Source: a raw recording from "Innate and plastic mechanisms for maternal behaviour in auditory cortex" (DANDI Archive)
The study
Pups away from the nest emit ultrasonic distress calls, and virgin females can learn to retrieve them while co-housed with a mother and litter. The authors imaged calcium in excitatory or inhibitory neurons of female auditory cortex during pure tones, pup calls and altered calls, asking how much sensitivity to calls is innate and how experience and oxytocin shape it.

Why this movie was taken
It is one of many recordings collected to compare responses across sounds and between pup-naive and pup-experienced females; it was not chosen for what it shows and may be uneventful. It shows left auditory cortex in vivo in mouse EV30 (C57BL/6), a co-housed, pup-experienced virgin. Pup calls morphed in tempo (changed interval between syllables) were played, but sound times are not stored. Two-photon imaging of a calcium indicator (type not recorded) in excitatory neurons; a cell brightens as calcium rises with firing. One grey panel, 230 frames, about 0.26 s apart, 0 to 58.62 s, an excerpt from raw frames 474-707 of 980. A five-frame running mean (1.3 s) and spatial smoothing blur brief events; fine flickering grain is photon noise. Contrast is fixed; motion and bleaching are uncorrected. Scale and depth are not recorded.

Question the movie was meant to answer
Do excitatory neurons in an experienced virgin's auditory cortex respond to tempo-morphed pup calls, and does this depend on the interval between syllables?

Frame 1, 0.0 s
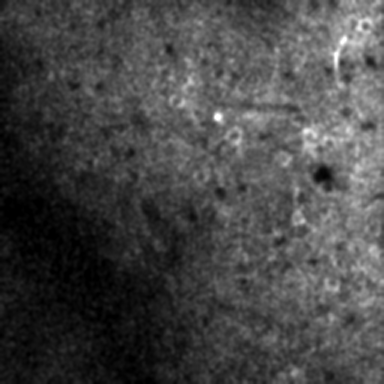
The excitatory neurons of this auditory cortex appear mostly near resting calcium, with a few somata standing out only modestly as rings from a diffuse glow. The rings suggest an indicator that fills the cytoplasm but is largely kept out of the nucleus. The glow is neuropil, the summed signal of many unresolved dendrites and axons. A thin, curved, bright process is probably a dendrite or axon lying in the imaging plane. The compact bright spot nearby could be a process seen end-on or an overfilled cell, and one frame cannot say whether either is active. Blood carries no indicator, so the straight dark line is probably a capillary and the large dark hole a vessel crossing the plane; smaller holes may be capillaries or unlabelled cells. The dim side of the field probably reflects shading by an overlying vessel or poor optical access, so silence there cannot be inferred.

When sound-driven input makes these neurons spike, voltage-gated channels admit calcium, which then clears over hundreds of milliseconds or longer. Local inhibition helps set which call rhythms get through. The experiment asks whether, after co-housing, these cells respond to calls with altered syllable intervals. Without sound times, brightening can show activity but not tempo tuning.

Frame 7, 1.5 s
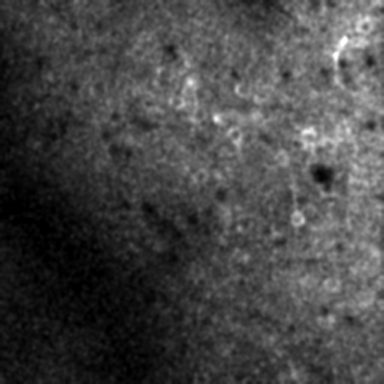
The tissue has probably shifted slightly in depth under the focal plane, so most of this interval's change is different anatomy coming into view, not new firing. The horizontal capillary, which carries no indicator and cannot report calcium, loses about a third of its contrast between 0 and about 1.5 s. Over the same period the compact bright spot dims and a crescent-shaped soma edge appears above the capillary's path. The large hole persists, as expected of a vessel running through depth. The neuron below that vessel keeps the thin process, probably a dendrite, that already rose from it at 0 s, so the plane has not moved far.

Such shifts in vivo commonly come from body movement or slow brain displacement, though the cause is not visible here, and axial shifts of several microns are known in behaving head-fixed mice [PMC7318612]. The running average may stretch a quicker shift. A spot among the somata left of the capillary also brightens, possibly from calcium entry, but because it changes along with the anatomy I cannot call it a response to sound.

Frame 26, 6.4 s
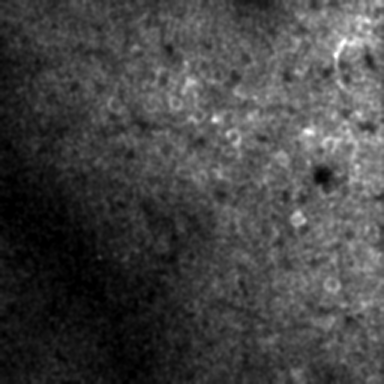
A small cell near the shaded edge of the field has probably fired: it cannot be told from the neuropil until about 2.8 s, roughly doubles in brightness at about 3.1 s and fades over the next second or so. A fast rise and slower fall is what spikes admitting calcium, followed by clearance, would give, and its position does not change. Just before it, at about 2.5 s, the neuropil also rises by about 4 to 7 percent over the upper part of the field and then subsides. The core of the large vessel does not brighten by a matching amount, so this is not stray light. It could be shared activity of many dendrites and axons, but slow refocusing could do the same.

The tissue itself is settling after the first shift. The capillary stays weaker than at the start, and the soma beside the brightest cell slowly gains contrast as the plane eases toward it. The faster changes in the outlines of other excitatory somata are no larger than photon noise, so they show neither firing nor a return of the old plane. Nothing here can be tied to a call.

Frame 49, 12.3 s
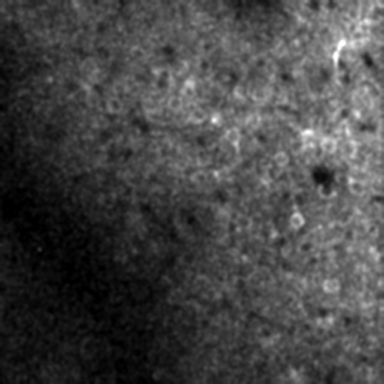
A small structure just to the left of the large vessel, below the cell on that side, is the clearest active element, brightening repeatedly while its surroundings hold still. It flickers up at about 7 s, then brightens at about 9.2 to 10.2 s and again near 11.5 to 11.8 s, and is back near its starting level by the end. Around its later peak a thin strand runs from it toward the cell above, so it is probably a neurite or a small soma with a process. Repeated bursts of spikes would produce such humps, whereas a passage through focus should have changed the neighbouring somata too. Its calcium seems to fall between humps, as clearance would predict.

The cortex is otherwise nearly stationary: images a second apart resemble each other no more than images 10 s apart, so the flicker in the outlines of the neuron below the vessel, the brightest cell and the curved process is mostly photon noise. A second small spot, just below the lower-right ring, is bright for about a second near 9 s. The neuropil climbs by only 2 to 3 percent toward the end, so any recruitment was sparse, and no sound can be assigned to it.

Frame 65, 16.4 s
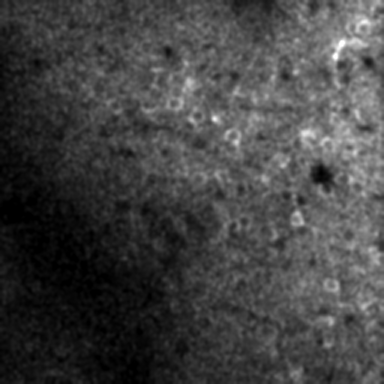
The small structure left of the large vessel brightens again, which strengthens the reading that it is active. It had fallen to its low level by about 13.5 s, then climbs from about 14.5 s, peaks near 15.6 s and is falling by 16.4 s, in the same place and with the same thin strand toward the cell above it. A neurite or small cell firing another burst would look like this. Because the somata and vessels around it hold their positions, a passage through focus is now the weaker explanation, though very local movement cannot be excluded.

The other excitatory neurons show no comparable change. The two cells left of the compact spot, the one to its right, the neuron below the vessel and the upper-right ring all stay at similar brightness, and the shifts in their outlines are what photon noise would give at this light level. The neuropil rises by 3 to 4 percent at about 12.5 to 13 s and settles within about two seconds. That is too small and too slow to be read as a call response without sound times, and slight drift could also cause it.

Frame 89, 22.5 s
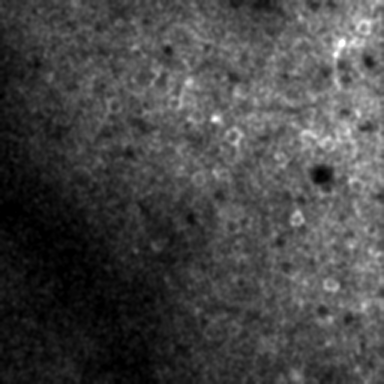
One excitatory neuron in the upper left has very probably fired a burst of spikes. Its soma is barely distinct at 17.4 s, brightens sharply to its peak at about 18.4 s, and then fades step by step, reaching half its peak rise after roughly half a second and nearly its starting level by 19.7 s. That fast rise and slower fall is how calcium entry during spikes and its later clearance should look. The vessels and other somata stay in place throughout, so a passage through focus does not explain it.

The immediate neighbours do not brighten with it, but the compact spot beside the capillary does, by about 40 percent over the same second, so at least two separated structures may have been active together. Compact as it is, the spot could be a process or a soma edge. The surrounding neuropil rises by only a few percent, so the activity was sparse. Sparse responses that vary between neighbours are known for auditory cortex [PMC5830453], but without sound times this burst could equally be spontaneous.

Elsewhere nothing separable happens. The upper-right ring, the cell left of the large vessel and the neuron below it hold their brightness, and their flickering outlines are consistent with photon noise.

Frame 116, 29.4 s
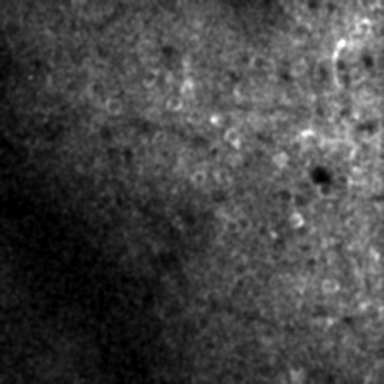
A patch of tissue around the lower-right ring brightens for about a second, the only clear change in an otherwise quiet cortex. It stands out from about 24.6 s, is strongest near 25 to 25.3 s and is gone by about 26.4 s. It includes the ring's own neighbourhood and a small irregular spot above it, while neuropil over the upper part of the field does not follow. Calcium entering a cluster of neighbouring dendrites, axons and perhaps the soma would produce a patch like this, since local excitatory circuits are densely interconnected. A very local tissue movement could imitate it, but the whole field shows none at that time.

The excitatory somata elsewhere give no sign of firing. The neuron below the large vessel, the cell to its left and the ring beside the brightest cell keep the same mean appearance as before, and their swings between ring, disc and streak are within photon noise. A small spot just below and to the left of the neuron below the vessel is faint and roughly constant, so it is probably a structure at rest. The neuropil over the rest of the field stays within a few percent, so no widespread response is supported.

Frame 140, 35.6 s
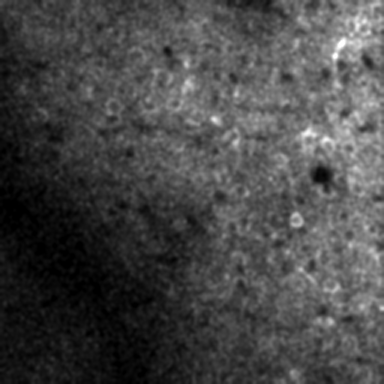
The cortex is quiet and nearly motionless for most of this stretch, with no excitatory soma showing a rise and decay. Averaged over several seconds, the brightest cell with the arc beside it, the curved process and the neuron below the large vessel with its probable dendrite look much as they did before, apart from a gradual weakening of the curved process's lower end and of that dendrite. Slow, small drift explains that fading. The quicker swings in outline are photon noise and say nothing about calcium. The stillness is useful: a real transient would have been visible here in any bright soma, so the cells in focus probably fired little.

This changes at the end. A thin process in the lower right, between the neuron below the vessel and the lower-right ring, becomes distinct at about 35.6 s with a bright bead on it, and the neuropil around it starts to rise. Because the five-frame mean spreads events by about half a second, this is the leading edge of something that may have begun slightly later. Calcium entry into a neurite would look like this, and so would a process tilting into focus.

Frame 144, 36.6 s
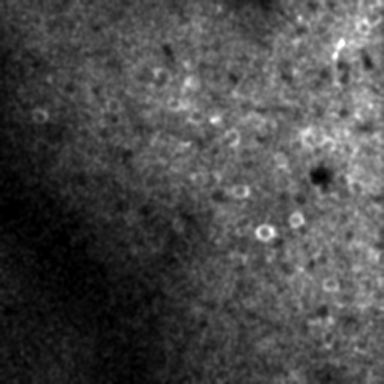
Several excitatory elements have become active within about a second, with the neuropil rising around them. The lower-right process and its bead are brightest at about 36.1 s. At the same time a soma near the shaded side, level with the capillary, lights as a crescent that closes into a ring, and another ring lights between it and the large vessel's lower left. A third soma, lower left of the cell beneath the vessel, starts slightly later: it is absent through 36.1 s, a full ring at 36.3 s and the brightest ring in the field by 36.6 s. Calcium entering cytoplasm lights the rim and leaves the indicator-poor nucleus dark, as seen here. The neuropil rises by about 11 percent in the lower right and 4 to 7 percent elsewhere, so this is the first event that looks like shared recruitment.

The vessels move little over these frames, and the established neurons keep their outlines, which favours firing over refocusing, although some displacement cannot be excluded. A burst of shared input could come from a sound, from spontaneous activity or from a movement of the animal. In mouse auditory cortex whisker twitches modulate some neurons, and sounds can trigger such twitches [PMC13326863]. Without sound times these cannot be told apart.

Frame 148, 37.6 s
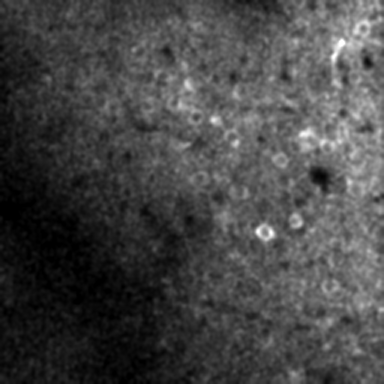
The neuron lower left of the cell beneath the large vessel is at its calcium peak, which strengthens the case that it fired. Its rim is strongest at about 37.1 to 37.4 s, more than twice the surrounding neuropil, and is weaker at 37.6 s, while its nucleus stays comparatively dark. The climb from 36.1 s is as slow as the averaging window would make it, so the true rise was probably complete within a few tenths of a second. This cell could not be seen before, as expected of a neuron that is dim at rest and brightens strongly when it spikes.

The rest of the group is already subsiding. The soma near the shaded side has lost its ring by about 37.1 s, the ring up and to the left of the bright one dims over the whole interval, and the lower-right process is gone. A small elongated structure to the lower left of the compact spot brightens in their place, peaking at about 37.1 s. Staggered onsets and fades across separated cells fit firing better than a single change of focus. The neuropil rise is still present at 37.4 s and falling at 37.6 s. The tissue has begun to shift slightly, so its contribution has to be judged from the decay.

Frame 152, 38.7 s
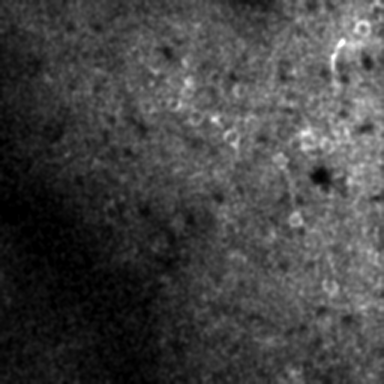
The bright neuron's calcium is probably being cleared while the tissue shifts beneath it. Its ring is still strong at 37.6 s, much weaker at 37.9 s and almost gone by 38.4 s. The averaging window hides the shape of this fall. Once it is allowed for, the brightness steps down from a peak near 37.1 s, with half of the excess lost in about half a second. A cell carried abruptly out of focus would have stayed bright and then vanished in one step. The ring to its upper left also fades gradually, from about 36.1 s, and the neuropil returns to its starting level.

The tissue does move: from about 37.4 to 37.9 s the whole field slips sideways by less than a tenth of a soma's width, the capillary loses contrast, and the new position is then held. By 38.7 s a thin neurite, probably a dendrite, is clear between the cell left of the large vessel and the cell below it, and another process emerges above the lower-right soma. The shift may have hastened the ring's loss, but the decline went on after the field had stopped moving. Firing is therefore the better explanation, and movement accompanied it. A call, a spontaneous event or a movement of the animal could each have set this off.

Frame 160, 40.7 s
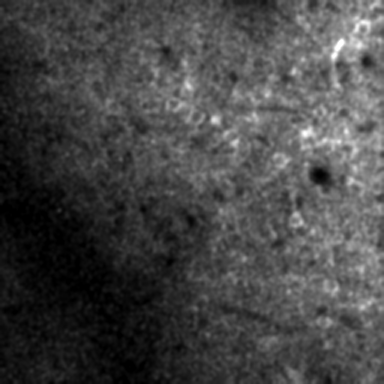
The cortex is settling after its shift, and the neurons show no new firing. The horizontal capillary, at its weakest near 38.5 s, regains its usual contrast by about 40.4 s, and the lower capillary, faint before, becomes easier to see. Neither carries indicator, so neuronal firing cannot explain their return. The field's overall position hardly changes, so this is a slow easing in depth rather than another jump.

The plane that results differs slightly from the one before the active episode. Beside the brightest cell a streak, probably a neurite, takes the place of the former soma arc, and the neurite between the cells left of and below the large vessel remains traceable. The formerly bright neuron is indistinguishable from the neuropil again, as it was before it fired, which fits a cell whose calcium is back at rest.

The neuropil brightens slowly by about 4 percent across the field toward 40.7 s. Such a gradual change could be activity returning or the same easing in depth, so I do not read it as a response. No soma shows a separable transient.

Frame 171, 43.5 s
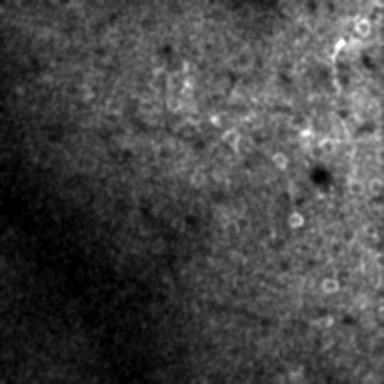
The cortex holds almost still, and the one local change is a small spot that lights just above the right-hand end of the horizontal capillary. It appears at about 41.2 s, stays bright to about 41.8 s and has faded by 42.5 s, without changing place. Calcium entering a short piece of dendrite or axon, or a bouton, would give a transient this brief and compact. A process passing through focus is less likely, because the capillary beside it and the neighbouring somata do not change.

The excitatory somata are otherwise steady. The neuron below the large vessel keeps its ring and faint upward process, and the streak beside the brightest cell persists. The upper-right ring remains brighter than it was earlier, with no decay, so a slow change of depth suits it better than a long calcium signal. The flicker in their outlines is photon noise.

The neuropil, about 4 percent up near 41 s, eases back toward its usual level by 43.5 s. With no soma rising in step and no sound times, a call response is not demonstrated.

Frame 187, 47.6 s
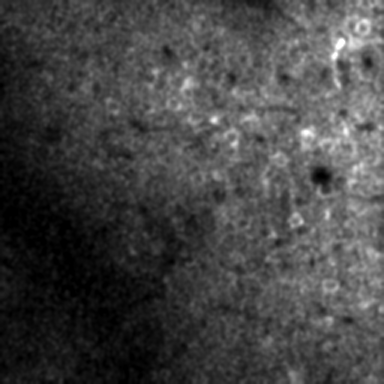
The cortex stays nearly still until the end of this stretch, and what changes is a few small structures. The structure left of the large vessel brightens again for about a second near 45 s, as it did earlier in the recording, so it appears to be a repeatedly active neurite or small cell. At about 47.1 s two further spots switch on together: one above and to the right of the brightest cell, where a thin process runs, and one to the right of the neuron below the vessel. Both rise in a single step and remain bright at 47.6 s. The field has not shifted by then, so simultaneous calcium entry in two neurites is more likely than refocusing, though the first spot is only just above noise.

The capillary and the excitatory somata look much as they did at 43.5 s. The brightest cell may gain about 10 percent, which is too close to noise to interpret, and the curved process keeps its lower end. The short dark line to the right of the large vessel, probably a capillary, becomes clearer toward the end.

The neuropil dips by a few percent near 46.5 s and is recovering by 47.6 s. Two spots do not amount to widespread recruitment, and they cannot be assigned to a call.

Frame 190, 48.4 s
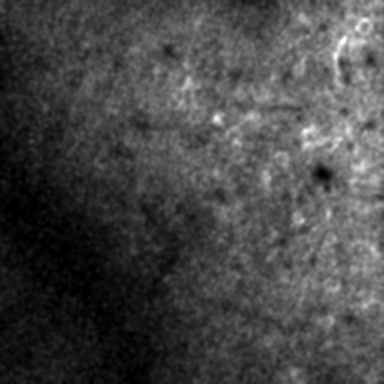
The cortex jumps to another position, and within about a quarter of a second the focal plane leaves the middle of several excitatory somata. The movement falls between about 48.1 and 48.4 s, blurred by the averaging so that it seems to begin near 47.9 s. The field slips sideways by about a fifth of a soma's width as the neuron below the large vessel changes from a ring to a small patch, the lower-right ring breaks up, and the crescent just under the vessel disappears. Meanwhile the curved process becomes a smoother, longer strand by 48.4 s, and a pale, teardrop-shaped profile, perhaps a soma edge, emerges to its left. Sharp anatomy appearing and vanishing together is what a displacement does, not calcium entry.

The brightest cell dims as its body opens into a C-shaped rim joined to its neighbour's arc. The bright spot above and to its right fades, while the spot right of the neuron below the vessel persists. Either could be a calcium signal ending or continuing, but the jump prevents a clean reading. The neuropil has risen by about 4 percent over this interval. Since the plane changed too, that cannot be credited to shared firing, and no call response is demonstrated.

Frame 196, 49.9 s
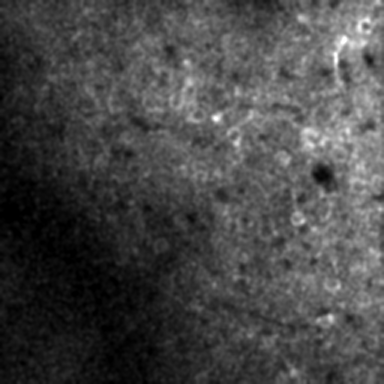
The cortex is easing back from its fast jump, and several excitatory somata return to focus with it over about 1.5 s. The cell right of the compact spot forms a ring again, the neuron below the large vessel becomes rounded with its upward process, probably a dendrite, and the brightest cell's C-shaped rim closes around its nucleus by 49.9 s. The teardrop-shaped profile beside the curved process fades over the same frames, as a soma edge leaving focus would. The order in which somata seem to appear is blurred by the averaging and says little about the cells themselves.

The horizontal capillary stays distinct but looks bent rather than straight, and the compact spot is bright and the curved process long. All three resemble the first second of the recording more than the period just before the jump, so the tissue is probably visiting a similar depth. Staggered firing could mimic returning somata, but not the changed vessel.

The neuropil is at its highest near 49 s, about 5 percent above its usual level, and eases slightly by 49.9 s. It rose with the jump, so a change of plane may explain it, and shared activity is possible. No soma shows a separable decay, so call responses remain undemonstrated.

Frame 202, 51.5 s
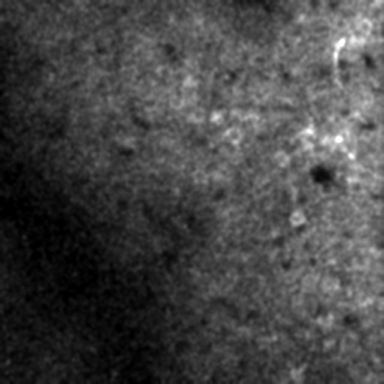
The cortex is sliding to another depth, and this time a beaded neurite appears as several excitatory somata leave the focal plane. From about 50.7 s the brightest cell's ring breaks into patches, while the material to its right gathers into a beaded strand. One bead brightens strongly by 51.2 to 51.5 s, and a second appears below it, toward the right, at 51.5 s. They line up like swellings along one axon or dendrite, probably the streak seen earlier beside this cell.

Calcium entry into a neurite could light such beads, and this rise is still under way. However, the upper-right ring and compact spot dim over the same frames, the neuron below the large vessel turns triangular, and the lower-right ring becomes a filled disc beside a second one. The horizontal capillary straightens and then fades along with the lower capillary. Focus therefore explains most of this; firing in the neurite remains possible. Neuropil shows no shared rise to suggest widespread recruitment.

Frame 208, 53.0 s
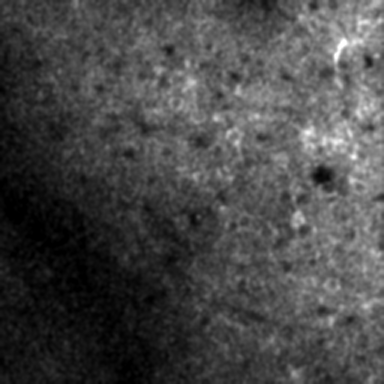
The cortex has moved to another position, taking the beaded neurite out of focus and replacing it with what looks like the rims of excitatory somata. Both beads stay bright until about 52.2 s, then fade together, and by 53.0 s a patchy arc lies in place of the larger one while the smaller is much reduced. Their brightest moment, about 51.7 to 52.2 s, coincides with a sideways excursion of the whole field that reverses as they fade. This rise and fall could still include a calcium transient, which the running mean would stretch, but the matching schedule makes firing in the neurite less likely than I allowed at 51.5 s.

By 53.0 s the field is holding its new position, and small dark profiles, probably unlabelled cells, nuclei or capillaries in cross-section, stand out across it. The horizontal capillary fades. The neuropil then brightens by about 3 to 5 percent over most of the upper field, reaching that level at about 53 s. The displacement is already over, so some of this could be shared activity in dendrites and axons, which would also make the unlabelled profiles look darker by contrast. Slow refocusing remains possible, and without sound times it cannot be called a response.

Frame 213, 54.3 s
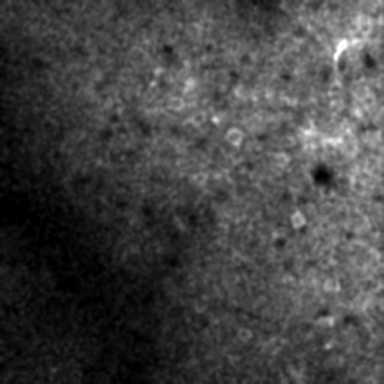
The neuropil falls back quickly, by about 5 percent between 53.2 and 54.3 s across most of the field, while the tissue holds its position. If the preceding rise was calcium in many dendrites and axons, this is its clearance, and about a second is a plausible time for that. A slight change of depth could also dim the glow, because neither the somata nor the vessels offer a sharp test here.

One small spot, just below the lower-right ring, is bright near 53.5 s and dim again by about 53.8 s. It lies where a spot flashed near 9 s, which favours a neurite or small cell that is active from time to time over a chance passage through focus. The small bead near the large vessel fades further, and the compact spot regains a little of the brightness it lost during the earlier movement, without a clear peak.

The excitatory somata show no separable rise. The neuron below the large vessel, the ring farther left and the lower-right ring change their outlines only within photon noise. A row of small blobs above the capillary's path may be a neurite, but it is too faint to judge. No call response is demonstrated.

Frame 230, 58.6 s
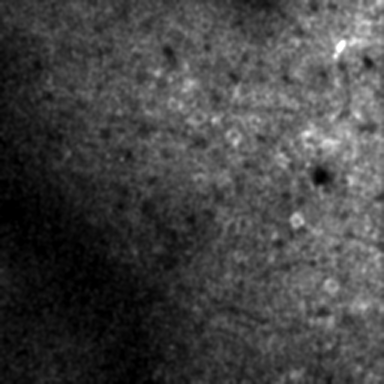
The cortex is nearly at rest, drifting only slowly, and no excitatory soma shows a clear transient. The lower end of the curved process weakens gradually over these four seconds, and a curved dark line, probably another capillary, appears beneath it by the end. Those are the changes a slow easing in depth would bring. The horizontal capillary stays fainter than it was for most of the recording, and the neuron below the large vessel keeps its ring and faint upward process.

The small structure left of the large vessel brightens once more between about 56 and 57.5 s, in the same place as its earlier episodes. Its repeated rises make it a likely active neurite or small cell, although the slow drift leaves this last one less certain. The cell left of the vessel and the lower-right ring change only as much as photon noise allows, and the compact spot ends dimmer without a calcium-like decay.

The neuropil sits slightly below its usual level and varies by only 1 or 2 percent, so there is no shared rise. Nothing in this last stretch demonstrates a call response or tempo tuning, and sparse firing in cells out of focus is not excluded.

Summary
In auditory cortex, sound-driven input makes excitatory neurons spike, and calcium enters and is then cleared; inhibition helps set which call rhythms get through. Here the indicator fills cytoplasm, leaving nuclei dark, so cells appear as rings in neuropil glow. Most cells looked modestly bright throughout.

From about 2.5 to 35 s the tissue was nearly still, with only slow drift, and most flicker in cell outlines was photon noise. Against that quiet background a few elements were active: a small cell near the shaded side at about 3.1 s, a structure left of the large vessel at about 7, 10, 11.5 and 15.5 s, and an upper-left soma at 18.4 s that rose sharply and faded over about a second.

The largest event came at 36 to 38 s. At least three somata and a neurite lit within about a second, the neuropil rose by about 11 percent in the lower right and less elsewhere, and the brightest soma then decayed step by step while the tissue shifted slightly. Larger displacements followed at about 48.4 s and 50 to 52.5 s, with little movement between or after. Beads seen at 51.2 to 52.2 s brightened with one of them.

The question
This movie does not answer the question. Some excitatory cells do show a rise and decay separable from movement, most clearly the soma at 18.4 s, and several were active together at 36 to 38 s. Without sound times, none can be assigned to a call or a syllable interval, and spontaneous or movement-related activity remains possible. Absence of response is not shown either: the running mean, weak signals, displacement and the dim side of the field could hide sparse firing. Nor can one experienced female, with no naive comparison here, show an effect of experience.

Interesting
1. The event at 36 to 38 s joined neuronal activity to a small tissue movement. Sounds can trigger whisker twitches in mice, and auditory cortex neurons are modulated around twitches, differently when a sound is the cause [PMC13326863]. I am fairly confident of firing, because the bright soma faded gradually and cells peaked at different times, but not of its trigger. Video and sound times, with unaveraged frames, would test this.

2. The tissue may revisit a similar level. At 0.0 and 48.4 s the horizontal capillary is distinct, the compact spot bright and the curved process long, and the fields match better than either matches the period around 40 s. Axial shifts of several microns are known in behaving mice [PMC7318612]. A calcium-insensitive label and a depth stack would separate them from firing.

3. The small structure left of the large vessel brightened again and again, near 45, 48 and 57 s as well as earlier. It is probably a neurite or small cell with spontaneous or sound-driven bursts; confidence is moderate for activity, low for identity. Aligning its episodes to the sounds would show which.

